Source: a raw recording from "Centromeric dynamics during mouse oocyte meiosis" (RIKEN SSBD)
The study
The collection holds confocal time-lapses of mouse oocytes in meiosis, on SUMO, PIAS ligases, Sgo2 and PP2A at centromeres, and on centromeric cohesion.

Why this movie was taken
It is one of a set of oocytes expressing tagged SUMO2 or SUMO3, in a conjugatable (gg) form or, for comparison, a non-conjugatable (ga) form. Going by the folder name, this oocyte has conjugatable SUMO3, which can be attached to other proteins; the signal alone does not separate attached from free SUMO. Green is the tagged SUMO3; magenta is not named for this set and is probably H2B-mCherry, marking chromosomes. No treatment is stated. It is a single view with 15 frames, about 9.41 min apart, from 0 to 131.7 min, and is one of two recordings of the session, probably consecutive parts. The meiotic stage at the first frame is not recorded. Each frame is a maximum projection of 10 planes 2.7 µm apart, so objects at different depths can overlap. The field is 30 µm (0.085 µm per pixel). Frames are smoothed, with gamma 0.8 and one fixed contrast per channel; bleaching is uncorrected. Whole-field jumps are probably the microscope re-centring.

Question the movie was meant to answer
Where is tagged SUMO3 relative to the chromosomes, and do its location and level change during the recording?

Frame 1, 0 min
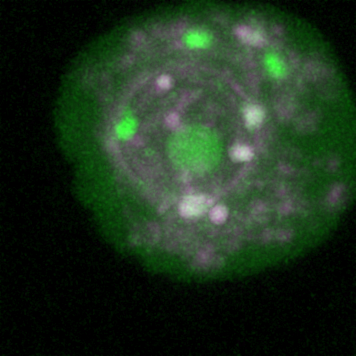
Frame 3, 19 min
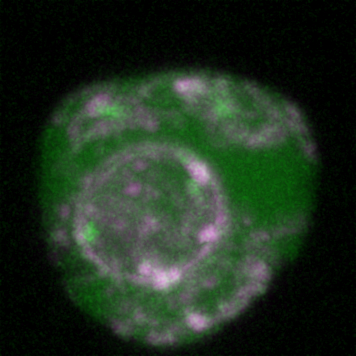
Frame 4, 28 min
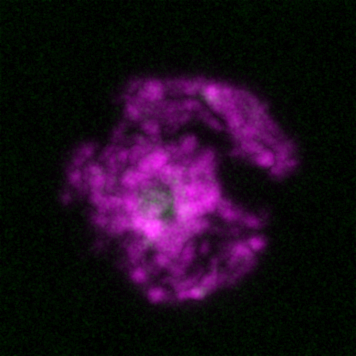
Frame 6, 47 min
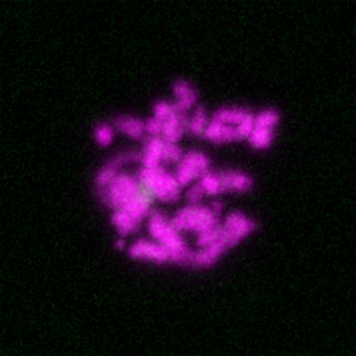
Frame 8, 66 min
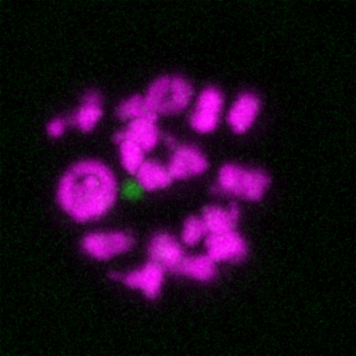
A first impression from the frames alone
The SUMO3 bodies look far too small to supply the rise in nucleoplasmic SUMO3 before envelope breakdown. My notes link the dimming bodies to the roughly 30% rise in nucleoplasmic SUMO3 by 19 min. The volumes do not support this. Three bodies about 1.5-2 µm wide fill roughly 0.1-0.2% of a 24 µm nucleus, so they would need to hold a few hundred times the nucleoplasmic concentration. The 4.5 µm sphere adds only about 0.7% of the volume. The larger source is probably elsewhere: SUMO3 released from the extensive diffuse chromatin as it condenses, continued import of newly made tagged SUMO3, or exclusion of SUMO3 from compacting chromatin. Mass release of SUMO3 from chromatin before breakdown would be a prophase-exit step in its own right. Maximum projection and gamma limit this estimate.

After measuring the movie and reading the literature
Bright SUMO3 bodies cannot explain rising nucleoplasmic SUMO3
Just before a mouse egg's nucleus breaks down, tagged SUMO in the space between its chromatin brightened in four of five eggs, and in the two eggs where small bright SUMO bodies could be weighed against that rise, the bodies held only a few percent of what was needed.

What could not be tested comes first: there are no plane-by-plane sums, no inert nuclear marker and no import block, so the cause of the rise is inferred, not shown.

The first reader argued that the bright SUMO3 bodies are too small to feed the rise in nucleoplasmic SUMO3 before the oocyte nucleus breaks down. That holds in 2 of 2 oocytes where it could be measured. In the main oocyte, depth-matched nucleoplasm steps up 19-25% between 9 and 19 min, or about 14% if a parallel 5% histone gain is brightness drift. Its three bodies hold about 3-4% of what is needed; the sphere holds about 4% and is gone before the step. In L17 the one bright body holds under 1%. Saturation and coarse planes could raise these several-fold, still short of a main source.

The rise occurs in the last nucleus-intact frame of 4 of 5 oocytes. The exception, L12, falls 23-28%, probably because its envelope already leaks. Earlier intervals are mostly flat, but not all: L12 rises 7% once and main up to 9% in deep regions. A simple simulation shows no rise from maximum projection when chromatin retracts, though it does not model every shape change.

Where does the SUMO come from? Contrast between chromatin and nucleoplasm falls in 5 of 5 oocytes in that frame, clearly for dense chromatin, only slightly for diffuse chromatin in L25. In main the projected mean is steady while the excess over nucleoplasm drops from 7.4 to 2.0, favouring redistribution; shrinkage could add about half. In L17 and L25 the projected mean itself rises 11-16%, so import or focus change remains open there.

The more exciting idea, mass release by deSUMOylation as an exit step from prophase, is not supported. The single oocyte with non-conjugatable SUMO3 also loses its chromatin contrast and also rises 10-13%. Its rise looks smaller than with conjugatable SUMO, but after histone normalisation it is 13% against 7-14%, so that difference is not evidence. One control oocyte cannot exclude a contribution.

Nearest paper opened: PMC9194678, which describes nucleoplasmic and heterochromatic SUMO in fixed mouse oocytes. What is left as new is the timing in living oocytes and the small budget of the bodies. The source paper could not be read. This is mainly a useful correction: the bodies are a bystander, and the cause of the rise needs raw planes.

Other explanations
1. Bodies or sphere supply the rise. For: main bodies dim in the same interval. Against: 3-4% of need, under 1% in L17; sphere gone before the step. 0.04.
2. Shrinkage alone. For: main -6.6%; ga -8.5% in area (about +14% if isotropic), enough for all of the ga rise. Against: L17 area unchanged, L25 about -2%; outlines vary 3-5% and some nuclei are cropped. 0.12 alone; likely contributor.
3. Import of newly made tagged SUMO. For: projected mean up 11% in L17 and 16% in L25. Against: mean flat in main and ga; nucleoplasm mostly flat in earlier intervals. 0.15.
4. Brightness or focus drift. For: H2B sum also rises 5-8% in the three gg oocytes that rise. Against: ga rises while H2B falls 3%; the size exceeds H2B in all four. H2B is itself altered by condensation, so it is an imperfect ruler. 0.12 as main cause.
5. Maximum-projection artefact. A simulation with constant nucleoplasm (true 19, noise-inflated to 22.6-22.7) gives no rise when chromatin retracts or loses SUMO contrast. One simple geometry only; z position and shape changes not fully modelled. 0.05.
6. DeSUMOylation-driven mass release (reader's preferred idea). Against: ga, which cannot be conjugated, loses chromatin contrast as strongly (excess 3.3->0.03), and its smaller raw rise (10-13% against 18-25%) is no longer smaller after H2B normalisation (13.3% against 7-14%). n=1 ga. 0.1 as an added component.
7. Early envelope leakage explains L12 (projected mean 19.7->12.5), not the rises.

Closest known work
Nearest opened: PMC9194678 (part read). Fixed mouse oocytes: SUMO mainly in nucleoplasm with deposits on peri-centromeric heterochromatin in maturing (growing) oocytes; SUMO leaves that heterochromatin on proteotoxic stress. Same: the two pools. Differs, and left as new: timing of the change in live oocytes just before breakdown, and the mass budget of bodies.
PMC4616058 (matched passages opened): SENP3 knockdown impairs breakdown and lowers SUMO-2/3 conjugates. No nucleoplasm/chromatin measurement in the passages read.
PMC8823707 (abstract; keyword search of its text found no SUMO, PIAS or SENP): proteins leave chromatin in early prophase and the nuclear barrier is lost early, chicken cells. Same kind of event, other proteins.
PMC4268692 (abstract only): chromatin SUMO conjugates rise at metaphase in C. elegans; different stage.

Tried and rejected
Unmatched darkest-percentile nucleoplasm (edge-biased). Projected sums as nuclear totals (cropping, projection). Body fits in main frame 3: one failed, and residual sites overlap chromatin. Automated body mask missed the visible L17 body in frame 3, so it was measured directly. My earlier point that ga rises less than gg: withdrawn, as it does not survive H2B normalisation. SUMO3gg_1_L12 as baseline: already after breakdown. One search refused, quota used.

